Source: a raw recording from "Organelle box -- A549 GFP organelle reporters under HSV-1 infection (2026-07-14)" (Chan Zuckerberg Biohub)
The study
Live A549 human lung adenocarcinoma cells, each well carrying one GFP-tagged organelle marker, are left uninfected or infected with mCherry-tagged herpes simplex virus 1 (HSV-1) at MOI 3 and imaged on a spinning-disk confocal.

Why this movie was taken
It is one field of many in a survey of organelle reporters with and without infection, and was not chosen for what it shows. This is infected well D1; the marker was also filmed in infected well C1 and uninfected wells A1 and B1. Top left: GFP-tagged NCLN, an endoplasmic reticulum marker (maximum projection, which may not span the cells' whole depth). Top right: label-free phase, reconstructed from brightfield, one plane. Bottom left: the virus's mCherry, a reporter of infection, one plane. Bottom right: Hoechst (DNA), one plane. Six frames, at 0, 3, 6, 9, 12 and 15 h after virus was added; 0.351 µm per pixel. Fluorescence is reduced in size, with gamma 0.7 and fixed contrast; bright parts can saturate. Bleaching, drift and focus are uncorrected. Cells can move, divide or detach unseen between frames.

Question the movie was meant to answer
Do the NCLN signal, cell shape, viral mCherry and Hoechst-stained nuclei change over 15 h after virus addition, and if so when and in which cells?

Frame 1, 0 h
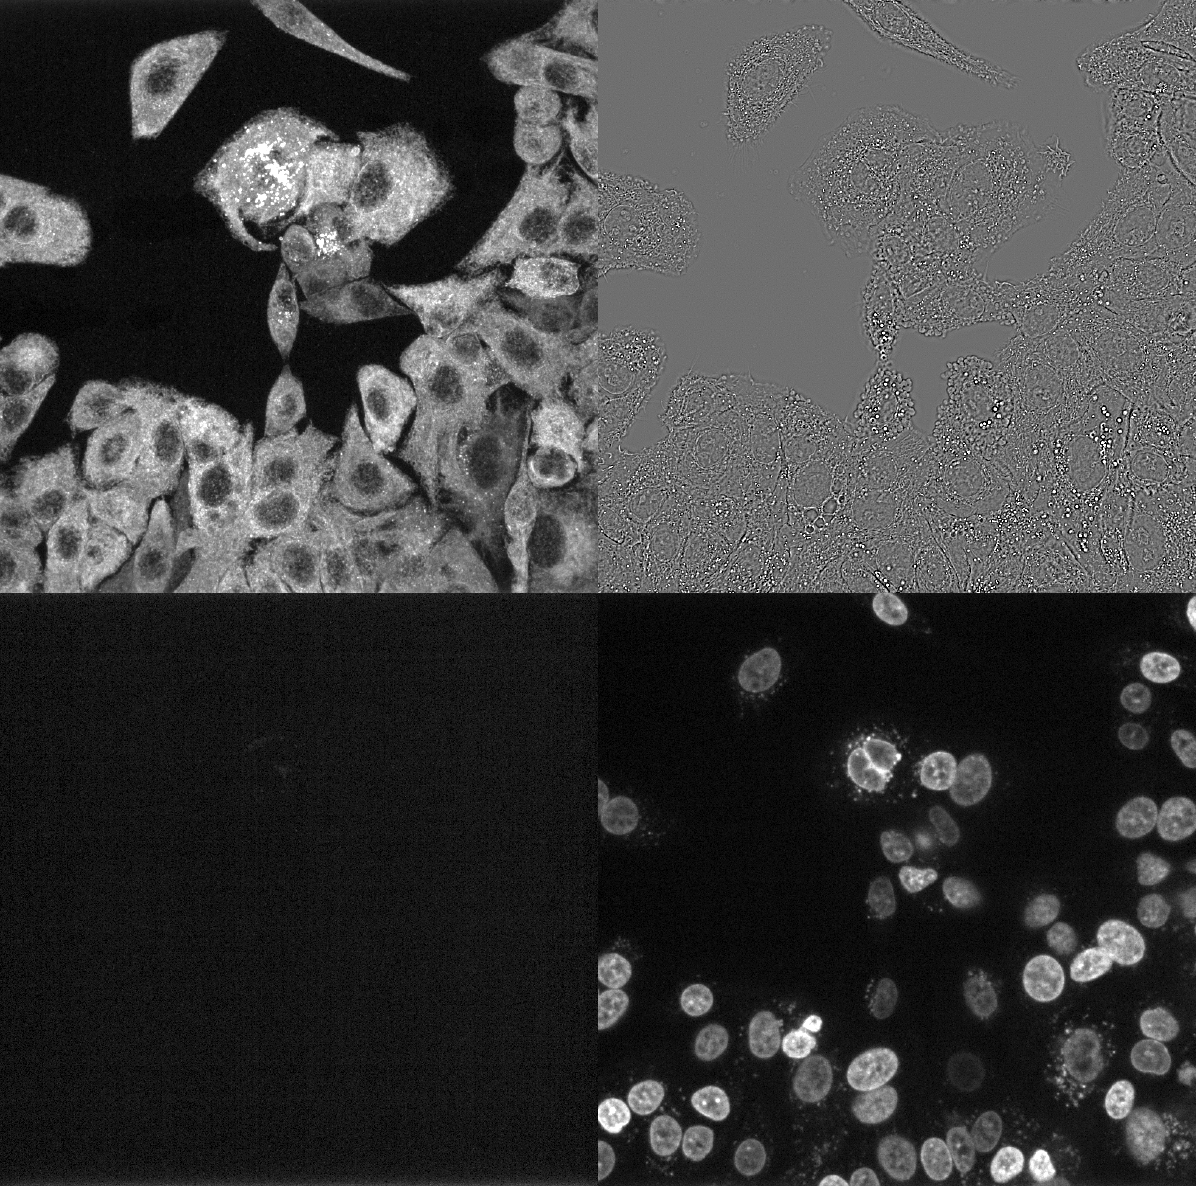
These A549 cells, lung epithelial cells growing as a loose sheet with open edges, carry GFP on NCLN (nicalin), a membrane protein of the endoplasmic reticulum (ER). In other work, nicalin belongs to a complex at the translocon that helps insert multi-spanning membrane proteins (PMC7505659). The ER is continuous with the nuclear envelope, and HSV-1 uses both: its DNA replicates in the nucleus, its glycoproteins are made in the ER, and its capsids leave through the nuclear membranes. The experiment asks whether this ER signal, cell shape and nuclei change as viral mCherry appears.

At 0 h the cells show no established infection. The mCherry is at background apart from a trace near the large cell in the upper cluster, probably autofluorescence, since viral genes have had no time to be expressed. NCLN fills the cytoplasm and leaves most nuclei dark, as expected for ER, with levels varying between cells. Most cells are spread and their nuclei are smooth ovals with textured chromatin.

Some cells differ before any viral effect. The large cell has dense bright NCLN-channel puncta, clustered nuclear lobes and Hoechst-positive cytoplasmic specks, perhaps lysosomal material. Several cells at the sheet's free edge are already covered in blebs, as a few uninfected edge cells are, and a few nuclei are small and bright. Blebbing, stress or death cannot later be blamed on virus automatically.

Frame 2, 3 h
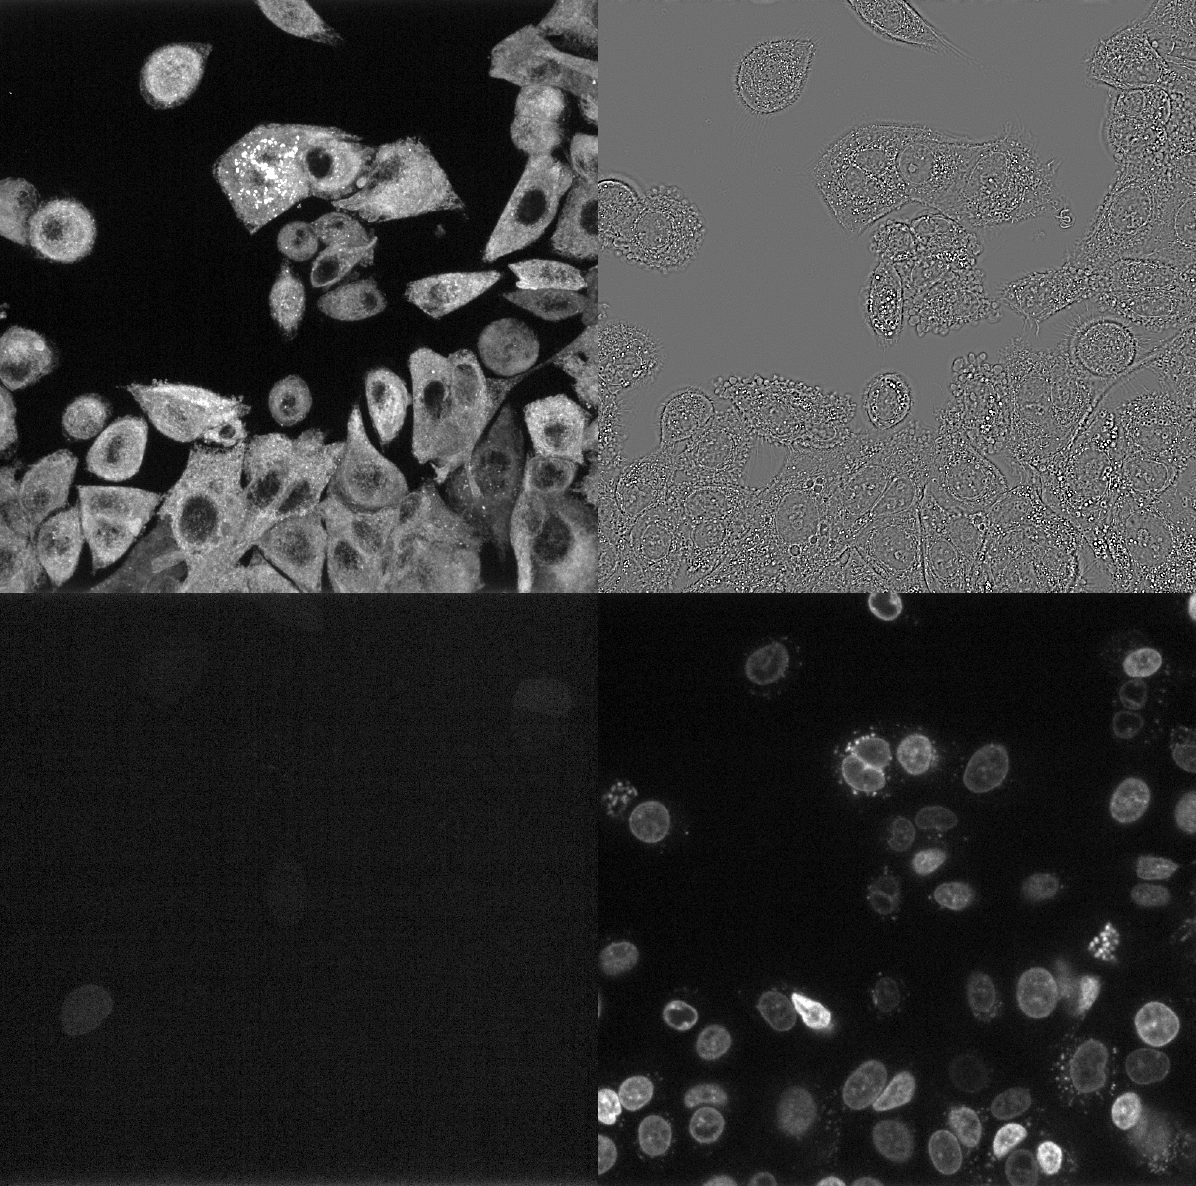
The sheet is coming apart: many cells retract their edges, lose contact with neighbours and round up, so cells cover about 49% of the field, down from 59%, and the first infected cells now express the virus's mCherry. The spindle-shaped cell below the upper cluster and its partner have separated. Several border cells still bleb, as some did at 0 h. NCLN remains cytoplasmic; its brightness in rounded cells may just reflect thickness.

mCherry is clearest in one rounded cell at the lower-left edge of the sheet and very faint in a few others, including the isolated teardrop cell. Their nuclei tend to have Hoechst-bright rims and dim centres. In other work, HSV-1 replication compartments push host chromatin outward (PMC6832731), so this probably marks early nuclear takeover.

Rounding extends to cells without detectable mCherry. Uninfected sheets imaged in the same way stay spread over these 3 h, so imaging alone does not explain it. Viral activity below detection is the likelier cause, since rounding and loss of cell contacts are typical of HSV-1 (PMC10317221), although a reaction to the inoculum itself is not excluded. Two other cells have DNA in separate bright clumps, either apoptotic fragments or scattered condensed chromosomes; their smooth, round, intact outlines favour mitosis.

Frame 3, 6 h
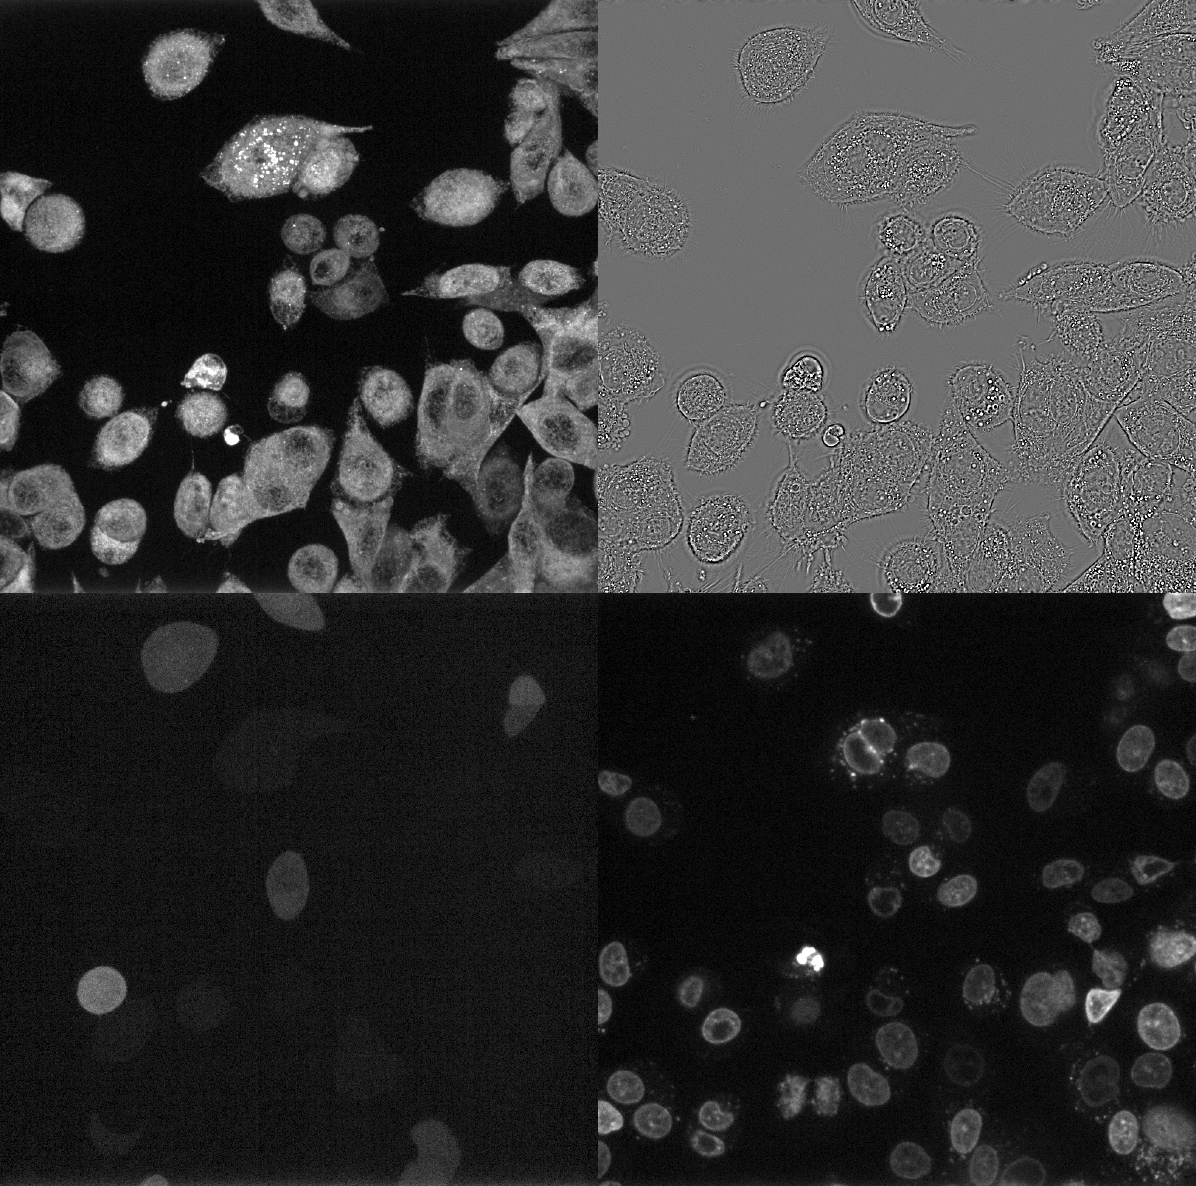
Infection is advancing unevenly: the rounded lower-left cell now makes much more mCherry, while the teardrop cell, the upper-edge cell, the small spindle cell and a pair at the right-hand border have become clearly positive. Different viral doses or times of entry probably explain the spread. Hoechst stays dim or rim-weighted in several positives, supporting nuclear takeover, though the pair's fading could be focus.

The sheet loosens further, to about 39% of the field, as cells round and leave thin retraction fibres. Uninfected sheets spread over the same hours, which ties this retraction to the infected wells. Blebbing has largely subsided. NCLN now overlies many nuclei, probably ER above and below them in thicker cells. The spindle cell's ER is uneven, with one lacy end.

Near the lower sheet edge, a cell has collapsed into bright NCLN and condensed DNA, probably apoptotic. It may be the cell with the dense nucleus at 3 h, and it lacks evident mCherry. Nearby, paired chromatin masses, each within its own lobe of NCLN, suggest late telophase in an mCherry-negative cell. Two smaller cells replace the right-hand cell with clumped DNA at 3 h, favouring mitosis there. A thin DNA strand still joins their nuclei, so the chromosomes probably did not separate cleanly.

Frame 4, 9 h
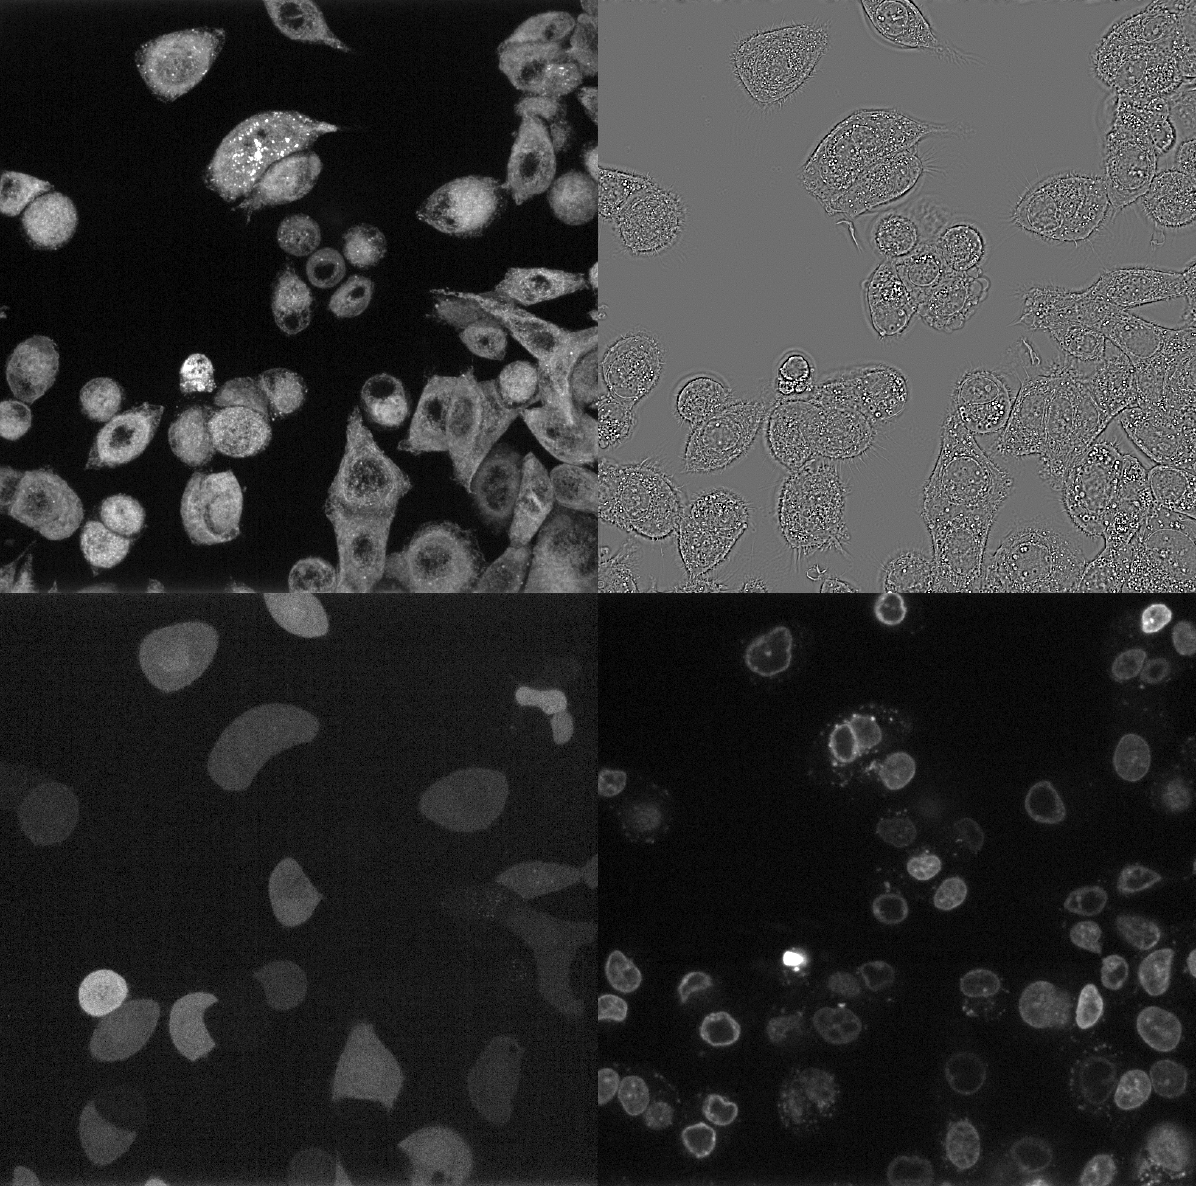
Viral gene expression now spreads through much of the sheet, reaching nearly half of the cell area. The large punctate cell, the isolated oval cell to its right, the spindle neighbour of the brightest lower-left cell and several border cells join the clear mCherry positives, while earlier positives mostly brighten. The left-hand cell beneath the collapsed one has gone from barely detectable to among the brightest. The staggered onset still fits differences in viral dose or entry time; some could be secondary infection.

Nuclear remodelling accompanies this: the teardrop, oval and lower-left spindle cells now show Hoechst rims around dim interiors, supporting host chromatin being pushed outward by replication compartments. mCherry is already somewhat stronger over the teardrop and spindle nuclei than in their cytoplasm. In the punctate cell only one of the two nuclear lobes is clearly rimmed.

NCLN remains in the cytoplasm, with no dimming clearly beyond that in uninfected wells. Dark nuclear areas reappear in several cells, so the 6 h overlap was partly reversible, while the oval cell's ER becomes patchy at one end. Large NCLN puncta persist but predate infection there.

Rounding and mCherry are not tightly linked: some right-hand positives are elongated, while small round cells in the central cluster lack mCherry, one of them blebbing. The collapsed cell remains condensed and mCherry-negative. The dividing pair's nuclei now overlap within what looks like one outline, so cytokinesis may have failed.

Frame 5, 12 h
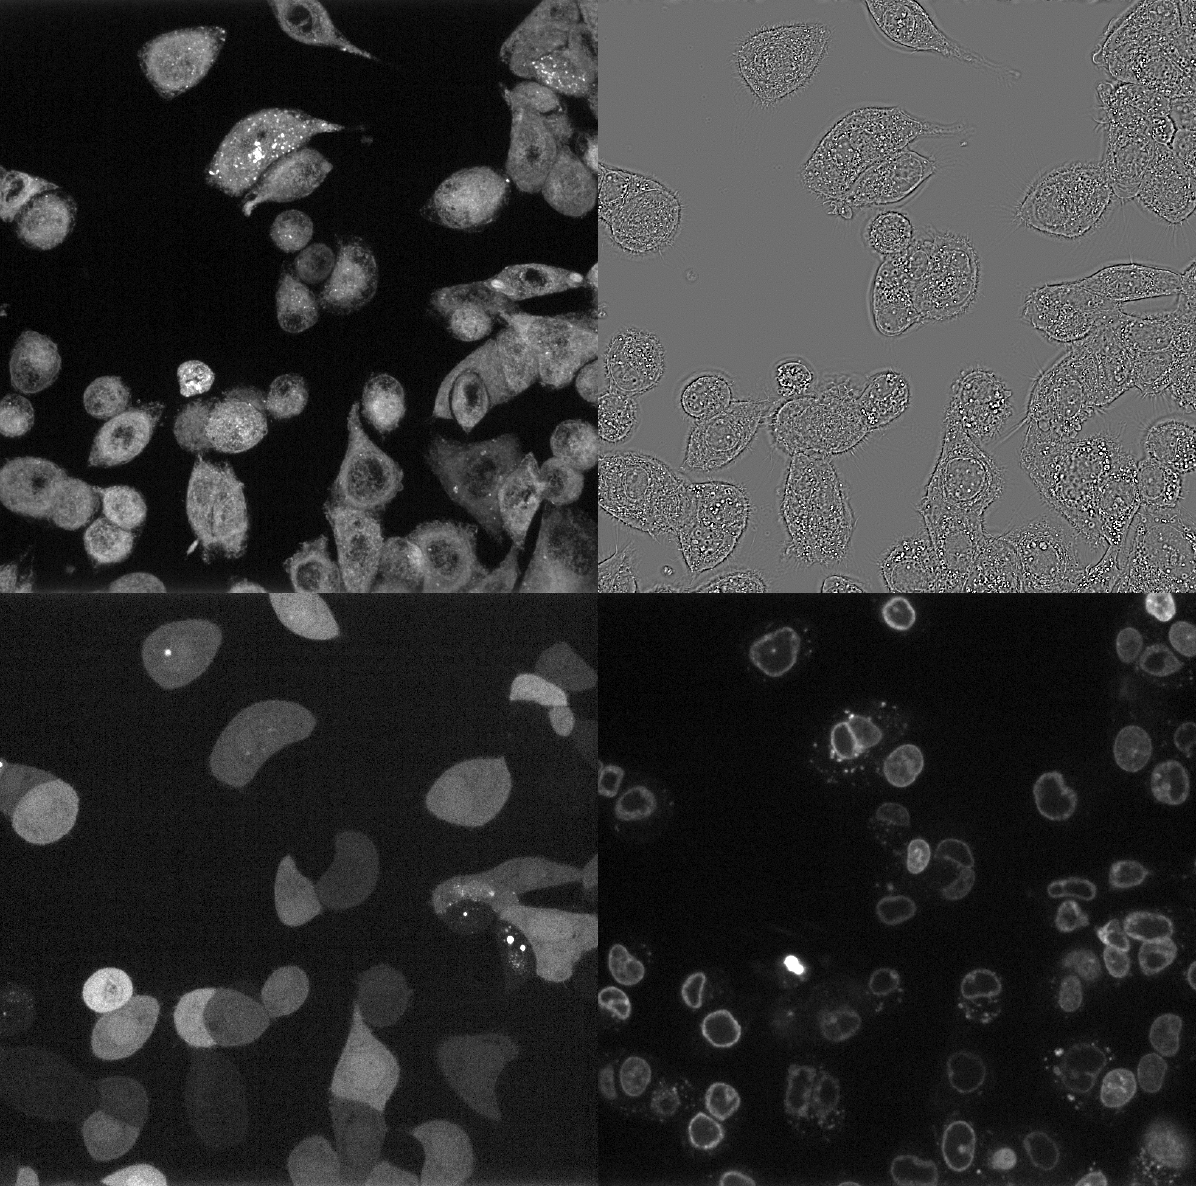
Viral expression now reaches most of the sheet. The left-edge pair, only faint at 9 h, brightens severalfold, and new positives include a large cell in the central cluster and the right-hand partner of the bright cell beneath the collapsed one. The infected cells remain attached and retain mCherry, so there is no widespread lysis. Rimmed nuclei become more common among positives, as in the left-edge pair, extending the nuclear remodelling.

Some cells may be fusing. Two central-cluster cells, both mCherry-negative at 9 h, are replaced by one outline with two dim, rimmed nuclei in continuous mCherry, and several nuclei crowd within an mCherry-rich patch on the right. HSV-1 glycoproteins are sufficient for cell fusion in other work (PMC10892784), but overlap or migration could look similar. Two nuclei can also follow incomplete division: the pair that divided at 6 h lies in one outline, now weakly positive, and both nuclei are rimmed.

NCLN persists without a clear infection-specific loss. The oval cell's ER is more even again, so its patchiness was transient, whereas a right-hand spindle cell gains compact NCLN patches at both poles, possibly locally gathered ER.

A bright mCherry punctum appears within the nuclear outline of the teardrop cell, perhaps a nuclear aggregate. In weakly labelled right-hand cells, puncta that were faint at 9 h become large and bright, perhaps aggregates or lysosomal material. The collapsed cell stays condensed and mCherry-negative.

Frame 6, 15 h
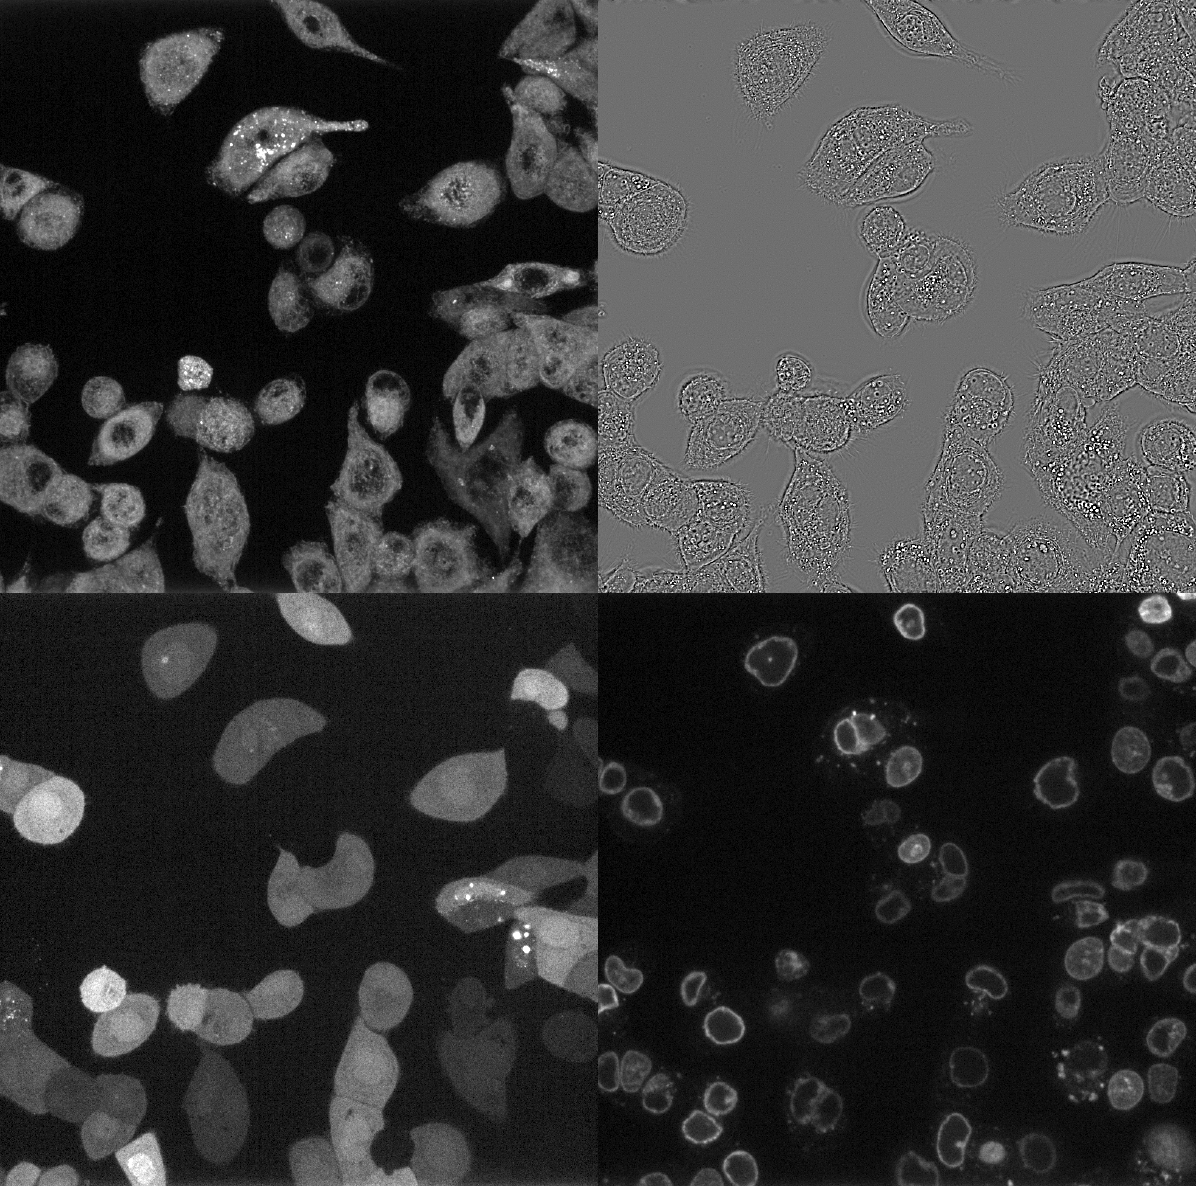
The possible fusion in the central cluster becomes harder to judge. The outline holding two nuclei roughly triples its mCherry and its sharp intensity step with the brighter left-hand cell disappears, so their cytoplasm could have joined. The left-hand cell loses nothing: it brightens too, and the total across the group doubles. New synthesis therefore dominates and could even the two out without any opening. The column near the lower edge also evens out with its boundaries intact, showing that late starters can catch up this fast on their own.

Most positives brighten. mCherry stays stronger over the nucleus than the cytoplasm in many, including the left-edge and lower-left spindle cells, probably because the reporter accumulates there. Rimmed nuclei persist in these cells. The spindle neighbour beside the large punctate cell stays mCherry-negative with textured chromatin filling its nucleus, supporting a link between rims and infection.

NCLN persists in the cytoplasm, but its brightness within cells is about a third below 0 h, somewhat more than the 14–27% fall in uninfected fields. A modest loss beyond bleaching is possible. The oval cell's ER turns lacy over its nucleus. The brightest round cell shrinks slightly and its edge turns ragged, suggesting late stress. The collapsed cell's DNA is much dimmer, through breakdown or a focus change, but it still lacks mCherry.

